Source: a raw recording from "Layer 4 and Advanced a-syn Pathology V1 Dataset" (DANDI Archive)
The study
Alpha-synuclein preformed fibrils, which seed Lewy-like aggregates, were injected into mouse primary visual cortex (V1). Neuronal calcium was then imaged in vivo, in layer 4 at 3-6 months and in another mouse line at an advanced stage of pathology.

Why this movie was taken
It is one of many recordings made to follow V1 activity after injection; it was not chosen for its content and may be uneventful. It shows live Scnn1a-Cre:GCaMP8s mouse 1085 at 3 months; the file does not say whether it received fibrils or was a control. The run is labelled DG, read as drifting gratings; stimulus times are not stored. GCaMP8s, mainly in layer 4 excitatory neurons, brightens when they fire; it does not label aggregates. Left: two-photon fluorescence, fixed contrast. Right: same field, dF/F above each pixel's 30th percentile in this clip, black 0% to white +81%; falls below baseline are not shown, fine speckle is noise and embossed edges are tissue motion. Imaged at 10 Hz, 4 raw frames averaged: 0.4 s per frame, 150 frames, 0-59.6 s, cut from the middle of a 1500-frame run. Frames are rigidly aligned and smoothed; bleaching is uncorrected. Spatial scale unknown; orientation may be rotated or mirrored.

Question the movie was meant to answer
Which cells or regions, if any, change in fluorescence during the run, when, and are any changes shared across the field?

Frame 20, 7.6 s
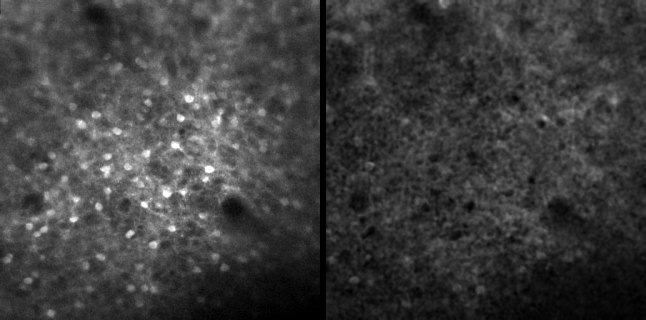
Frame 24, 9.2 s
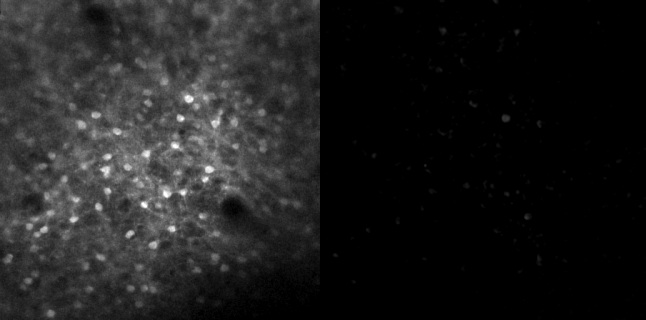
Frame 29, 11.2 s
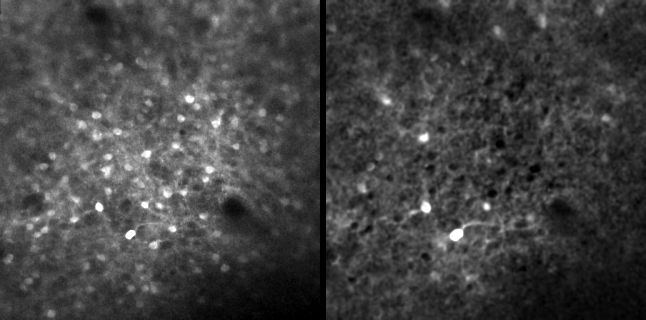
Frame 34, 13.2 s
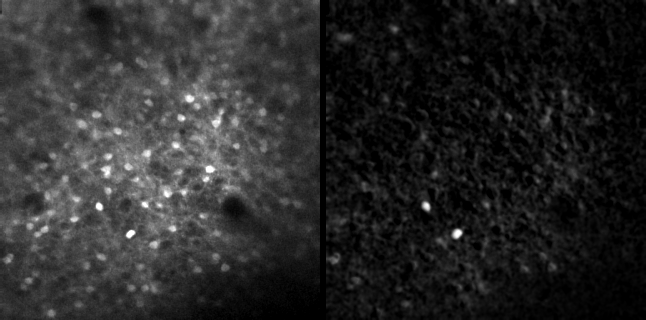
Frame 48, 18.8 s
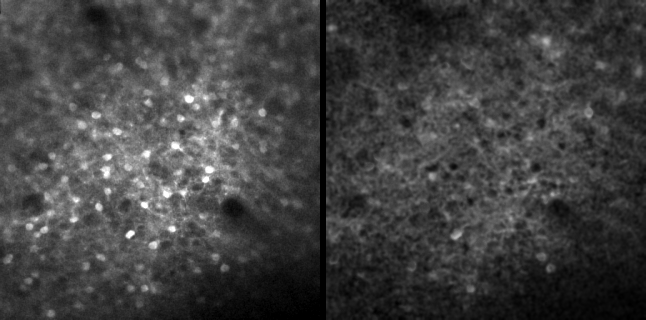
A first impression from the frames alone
Single neurons may return on a cycle of about 16 s, nested in the 4 s population rhythm. In the frames and notes, the dim-side neuron is strongly raised at 4.8, 36.8 and 52.4-52.8 s, spacings of about 32 and 16 s. The burst-leading neuron's events include 11.2, 28 and 43.2 s, and 16, 31.2 and 47.2 s, two series each spaced about 15-17 s. Inference: if each grating epoch lasts about 4 s, a fixed sequence of four would bring a neuron's preferred orientation back every 16 s. This goes beyond the 4 s recurrence in the notes and makes a prediction. Against it, the dim-side cell has no clear strong event near 20.8 s, the leader also fires near 19.2 s, and its early partner returned after about 20 s. With so few events, chance alignment is a serious possibility.

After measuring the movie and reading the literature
Apparent 16-second neuron cycle cannot be established
Three neurons chosen by eye flash at times that include gaps of about 16 seconds, but cells in this field mostly fire on a shared 4-second beat that makes such gaps easy to find, and a one-minute clip is too short to show or exclude a true 16-second cycle.

The decisive tests, a full-length recording and a comparison with the stimulus script, could not be run. On the one-minute clip, a 16 s return of single layer 4 neurons can be neither shown nor excluded.

The flashes are real. The neuron beside the dim corner brightens at 4.8, 36.8 and 52.8 s, well above noise, as a compact cell body with little residual motion. The shared rhythm is real too: the field's dominant period is 3.97 s, and 596 pooled events tend to share its phase. Its phase from run start agrees in 5 of 5 gratings movies and differs in the 1 spontaneous movie. I infer stimulus timing; that cause is untested.

The 16 s reading is weaker. The leader, split by the first reader into two 16 s series, peaks at 12.0, 16.4, 19.2, 22.4, 27.6, 31.6, 43.2 and 47.2 s, so it answers near-consecutive 4 s cycles under slow changes of responsiveness. On a 4 s lattice every gap is a multiple of 4 s, and choosing among events readily yields 16. The dim neuron is the best case (peak p 0.006-0.015; 0.030 filter-matched), but it is weak near 20.8 s, fires again at 56.4 s, and ranked 11th to 13th of 274 regions. The other two chosen cells lose significance with small changes of region and filter.

Across regions, 24 of 104 contained a 16 s-congruent triple against 18.2 expected (p=0.15), and 5 of 104 were fully congruent against 1.5 (p=0.089). Pairs four slots apart numbered 104 against 86 (p=0.17). Population similarity showed nothing at 16 s. A sensitive but permissive count was positive at 16, 20 and 32 s here (p as low as 0.000 at 16 s) and in other movies, including the spontaneous one (p=0.025 at 16 s). Its filter-matched version gave p=0.15-0.39 here and no 16 s excess in 0 of 5 other movies reaching significance. That version missed planted 16 s cells in half the runs even at 20%, so its silence is weak evidence.

The excerpt could have produced the impression: 60 s hold under four 16 s cycles, and events were chosen from still frames. Averaging four raw frames blurs time by 0.4 s and would not create 16 s gaps. Saturation clips the leader's amplitudes.

What is seen fits ordinary grating-locked activity; most layer 4 neurons respond to gratings. The record gives no trial structure. I put alignment at about 70%, a fixed 16 s order at 12% and a 32 s order at 13%. Nothing here bears on synuclein pathology, since this mouse's treatment is unknown.

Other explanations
(1) Fixed sequence of four gratings, 16 s return: about 12%. For: the items listed as against above. Against: leader answers consecutive slots; dim cell weak at 20.8 s and fires again at 56.4 s; leader and partner lose significance with small region or filter changes; no interval or similarity excess.
(2) Fixed sequence of eight directions, 32 s return, opposite directions adding a 16 s component: about 13%. For: dim 4.8 to 36.8 s and leader 11.2 to 43.2 s are 32 s apart; a 32 s bump in mean autocorrelation here and in the 6-month movie; filter-matched p 0.08-0.125 here, 0.03-0.06 in rec_16238717. Against: p 0.16-0.28 here at other phases, p 0.16-0.83 in three other gratings movies; similarity z=0.0; spontaneous movie p=0.013-0.020 at two filters with the permissive shuffle.
(3) Other, including motion, neuropil bleed or clipping: about 5%. Compact somata and ~0.2 px residual shift argue against motion; leader saturation is real.
Randomised versus fixed order cannot be decided without the stimulus log. Epoch similarity across runs showed no consistent shared order (mean r 0.07-0.10 at zero shift, similar at other shifts), though this movie and rec_16238766 gave 0.26-0.51.

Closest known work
Nearest: PMC7092962 (opened, passages): about 90% of mouse V1 layer 4 neurons respond to gratings. Same: layer, stimulus type, two-photon imaging. Differs: another dye, ~0.8 Hz imaging, no recurrence analysis. Left as new: nothing established; a 16 s return would follow from a fixed stimulus order. PMC6448874 (opened, passages): 8 directions, 3 s grating plus 5 s gray, random order, five repeats, anaesthetised V1. PMC9981605 (opened, passages): random against rotating grating sequences in layer 2/3, at 4 Hz. PMC8643497 (opened, passages): fibril-seeded mice, layer 2/3 somatosensory cortex, raised activity and synchrony. PMC11785254 (opened, passages): fibril-seeded cortex, hyperexcitability. None of the passages read reports a 16 s cycle.

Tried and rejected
Needed but not possible: the full 1500-frame run, and comparison with the stimulus script. Run now at review: filter-matched count in the two remaining gratings movies and at other phases, its positive control, and congruent-event counts.
Epoch-vector correlation: insensitive, 16 s z at most 1.1 with 40% planted. Lag profile: weak for 16 s (z 0.4-1.4 at 40%). Mean variance by slot class: p=0.955; found 20% planted (p 0.01-0.045), not 10%; biased low by slow drift. Tail count, filtered epochs shuffled: found 3% planted (p<=0.005) but also raised 16 and 32 s in the spontaneous movie, so not specific; that filtering causes the excess is my inference. Shuffle-then-filter: specific but weak; the 32 s control is also weak (20% planted, p 0.03-0.08). Cross-run similarity: apparent agreement fell away on average after lag matching. Same-field matching failed (image r 0.11, -0.03), so cells were not followed between runs.

